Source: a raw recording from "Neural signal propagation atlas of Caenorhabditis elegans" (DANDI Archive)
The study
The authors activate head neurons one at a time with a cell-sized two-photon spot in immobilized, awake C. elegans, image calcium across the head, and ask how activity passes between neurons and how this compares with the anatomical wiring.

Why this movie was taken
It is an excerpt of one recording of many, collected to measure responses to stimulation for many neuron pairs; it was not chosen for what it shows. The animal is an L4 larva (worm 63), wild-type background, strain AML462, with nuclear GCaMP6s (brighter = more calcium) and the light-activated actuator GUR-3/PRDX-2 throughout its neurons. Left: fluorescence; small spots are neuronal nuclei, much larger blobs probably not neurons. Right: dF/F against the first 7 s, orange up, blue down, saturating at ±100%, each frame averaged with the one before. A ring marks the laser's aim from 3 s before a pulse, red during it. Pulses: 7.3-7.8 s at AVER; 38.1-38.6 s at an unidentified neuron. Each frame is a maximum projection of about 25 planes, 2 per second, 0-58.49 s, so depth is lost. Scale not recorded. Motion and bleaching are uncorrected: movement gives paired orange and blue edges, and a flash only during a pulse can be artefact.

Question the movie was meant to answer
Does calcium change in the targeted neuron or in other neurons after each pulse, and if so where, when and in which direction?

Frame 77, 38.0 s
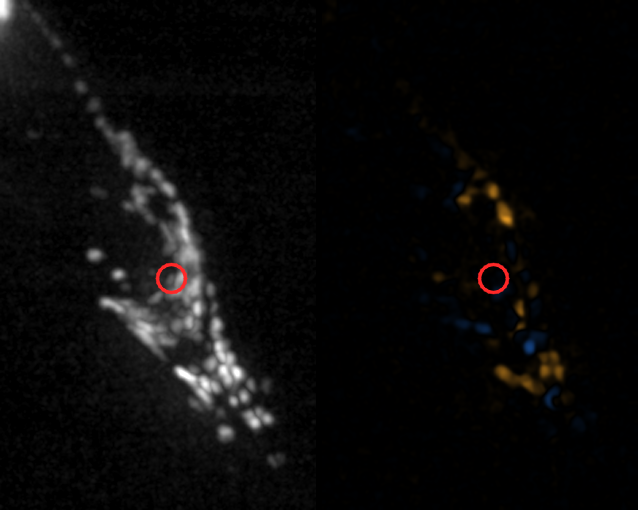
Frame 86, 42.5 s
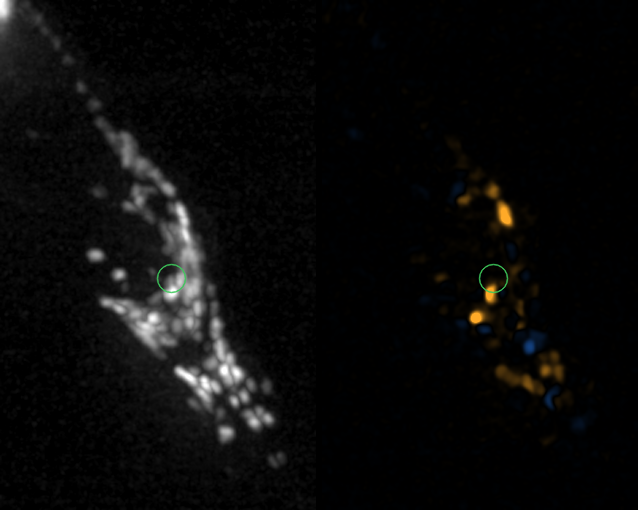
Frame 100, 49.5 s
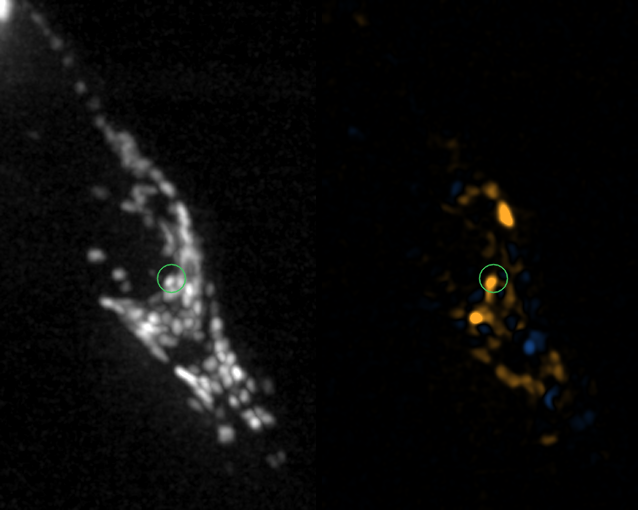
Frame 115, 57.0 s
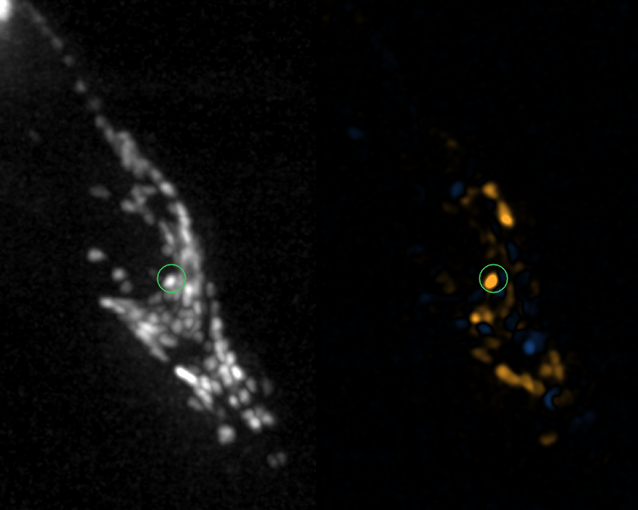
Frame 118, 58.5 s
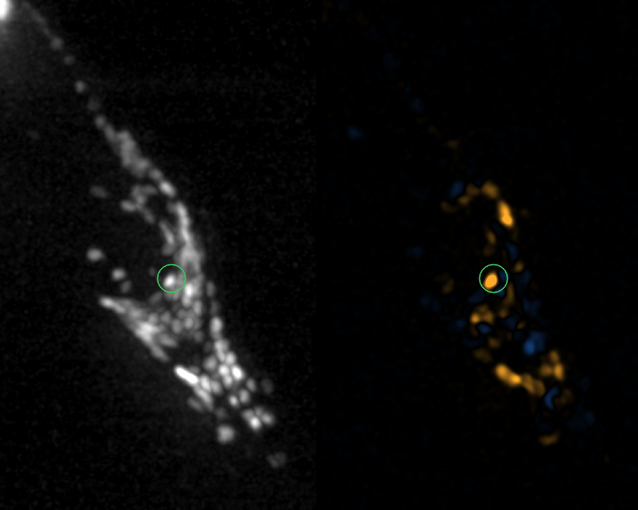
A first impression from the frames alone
Staggered local sequence after the second pulse: small prompt step, two large transients, then a neighbour's rise. Seen: the off-centre ring nucleus is about a third up by 39.5 s. Two neurons start near 40.5 s and reach about three and four times their signal by 42.5 s. The nucleus nearest the aim starts only near 44 s. From about 46 s the fading and rising nuclei are visible side by side, so this is not one nucleus sliding. Inference: a relay from the stimulated site, feedback onto the target, or a coincidental spontaneous sequence. The order is unusual because the best-aimed nucleus is last and the largest changes lie outside the ring.

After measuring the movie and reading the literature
Neighbours light up before a slow target neuron
After one laser pulse aimed at a worm neuron, a nucleus at the edge of the aim brightened at once, two neurons outside the aim flared together about one to two seconds later, and the one nearest the aim rose last; this was seen once, and neither the cause nor the cell actually hit could be established.

First, what could not be tested: no second pulse at this neuron, no target depth, and no cell identities were available. So the order of events is seen, and its cause is not.

After the one pulse at this site (38.1-38.6 s), a nucleus at the right edge of the aim (A) stepped up about 27% from the pulse on. B, just outside the ring, and C, farther across the head, then rose together to more than three times their level, starting about 1-2.5 s after pulse start. D, nearest the aim, started at 3.4-5.2 s depending on method and climbed four-fold. By every method D follows B and C. Movement was under about half a pixel, and B and D are visible together as B fades. The maximum projection cannot have made four-fold changes, but it hides depth: it may merge neighbouring nuclei, inflate or dilute A, and prevents saying whether A or D was hit. I used the left panel, so the two-frame averaging of the right panel does not affect onsets. The short excerpt prevents a repeat test.

The pulse-frame flash lit A, D and an adjacent spot by about half or more, B by a quarter, and C hardly at all. Direct light is therefore an unlikely cause for C, and possible for the others.

Is it linked to the pulse? In a 3-s-rise scan B and C were the only 2 of 70 nuclei above 1.8x, both after this pulse. Other measurements weaken that. A looser detector also found two nuclei rising together at 18 s. A pseudo-pulse at 18 s in this clip gave 8 nuclei at 1.5x or more, against 7 after the real pulse. Over four movies, strong rises (2x or more) were about twice as frequent after real pulses, 15 in 8 against 9 in 10, without independent windows. A drifted up beforehand, A and B already covaried, and E may have started before the pulse.

Is "target last" unusual? No. Ring-mean onsets of 2.9-6.2 s occurred at 4 of 6 timed pulses in three other animals, and in 3 of 6 an off-ring nucleus led the ring. Some of those ring signals may come from neighbours, and AIYR's delay depends on the region measured. The complete sequence was found in none of the five other movies.

The nearest paper I opened is the source, PMC10632145, which reports variable downstream responses and tests of spatial restriction. What remains is one well-measured example of a known kind: evoked downstream activity with a slow ring response (about 0.5), or coincidence (about 0.3). A feedback relay (about 0.05) is not needed.

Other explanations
1. Coincidental spontaneous or state-related activity (about 0.3, raised). For: pseudo-pulse result above; over four timed movies, nuclei at 2x or more averaged 0.9 per pseudo-pulse (9 in 10) and 1.9 per real pulse (15 in 8), a two-fold excess from overlapping, non-independent windows that also fall within 30 s of an earlier pulse. Two nuclei, (166,187) and (184,221), rose together at 16.5-18 s. Against: B and C are larger and faster than any rise of their own earlier in the clip (at most 1.23x and 1.27x in the 3-s metric). The earlier enrichment, 6 of 17 detections in 28 of 214 s, p=0.017, was post hoc, counted duplicates and included one ring nucleus; I do not rely on it.
2. Light reaching several nuclei directly, with different delays (about 0.13). For: flash in A, D, (190,276) and B. Against: none in C; paper reports no activation at 4 um axial offset and none in most close neighbours.
3. Serial relay with feedback onto D (about 0.05). For: order only. Against: late ring responses are common without any demonstrated loop; D may not be the target.
4. Motion, focus or ring artefact: about 0.02 for B, C and D; a partial contaminant of A's size.

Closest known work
PMC10632145 (opened, passages): nearest. Same method and data; reports downstream responses with variable timing, and kernels that give their timescales. Left as new: only this single unrepeated example of ordering, with unidentified cells.
PMC11228852 (TWISP, opened, passages): same strain system; says GUR-3-dependent transients have rise and fall times similar to odour-evoked ones. No such sequence in the passages returned.
PMC8454901 (search result only, not opened): theory of time-dependent functional connectivity.
PMC13246447 (search result only, not opened): neural sequences during turns; ordered activation, but linked to behaviour.

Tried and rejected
Nucleus sliding or drift (rejected). Bleed of B into D as the cause of the late rise (unmixing kept D late). Flash as a guide to the hit nucleus (undecided). Pre-pulse frame-difference correlations (shared sweep noise). Hinge fits for both 316 targets and the 062 second target (unusable latencies).
Corrections to my first version: it said B and C were the only steep rises anywhere in the clip; that holds only for the 3-s scan of a check, since a check (80% threshold) also found two nuclei at 18 s and a check found others over longer windows. It counted the 062 second target as delayed; its ring mean rises by 1.0 s, so it is withdrawn. For AIYR the ring mean starts at 3.1 s but a sub-region at the ring's edge at 1.1 s, so its delay is region-dependent. One script failed on syntax.

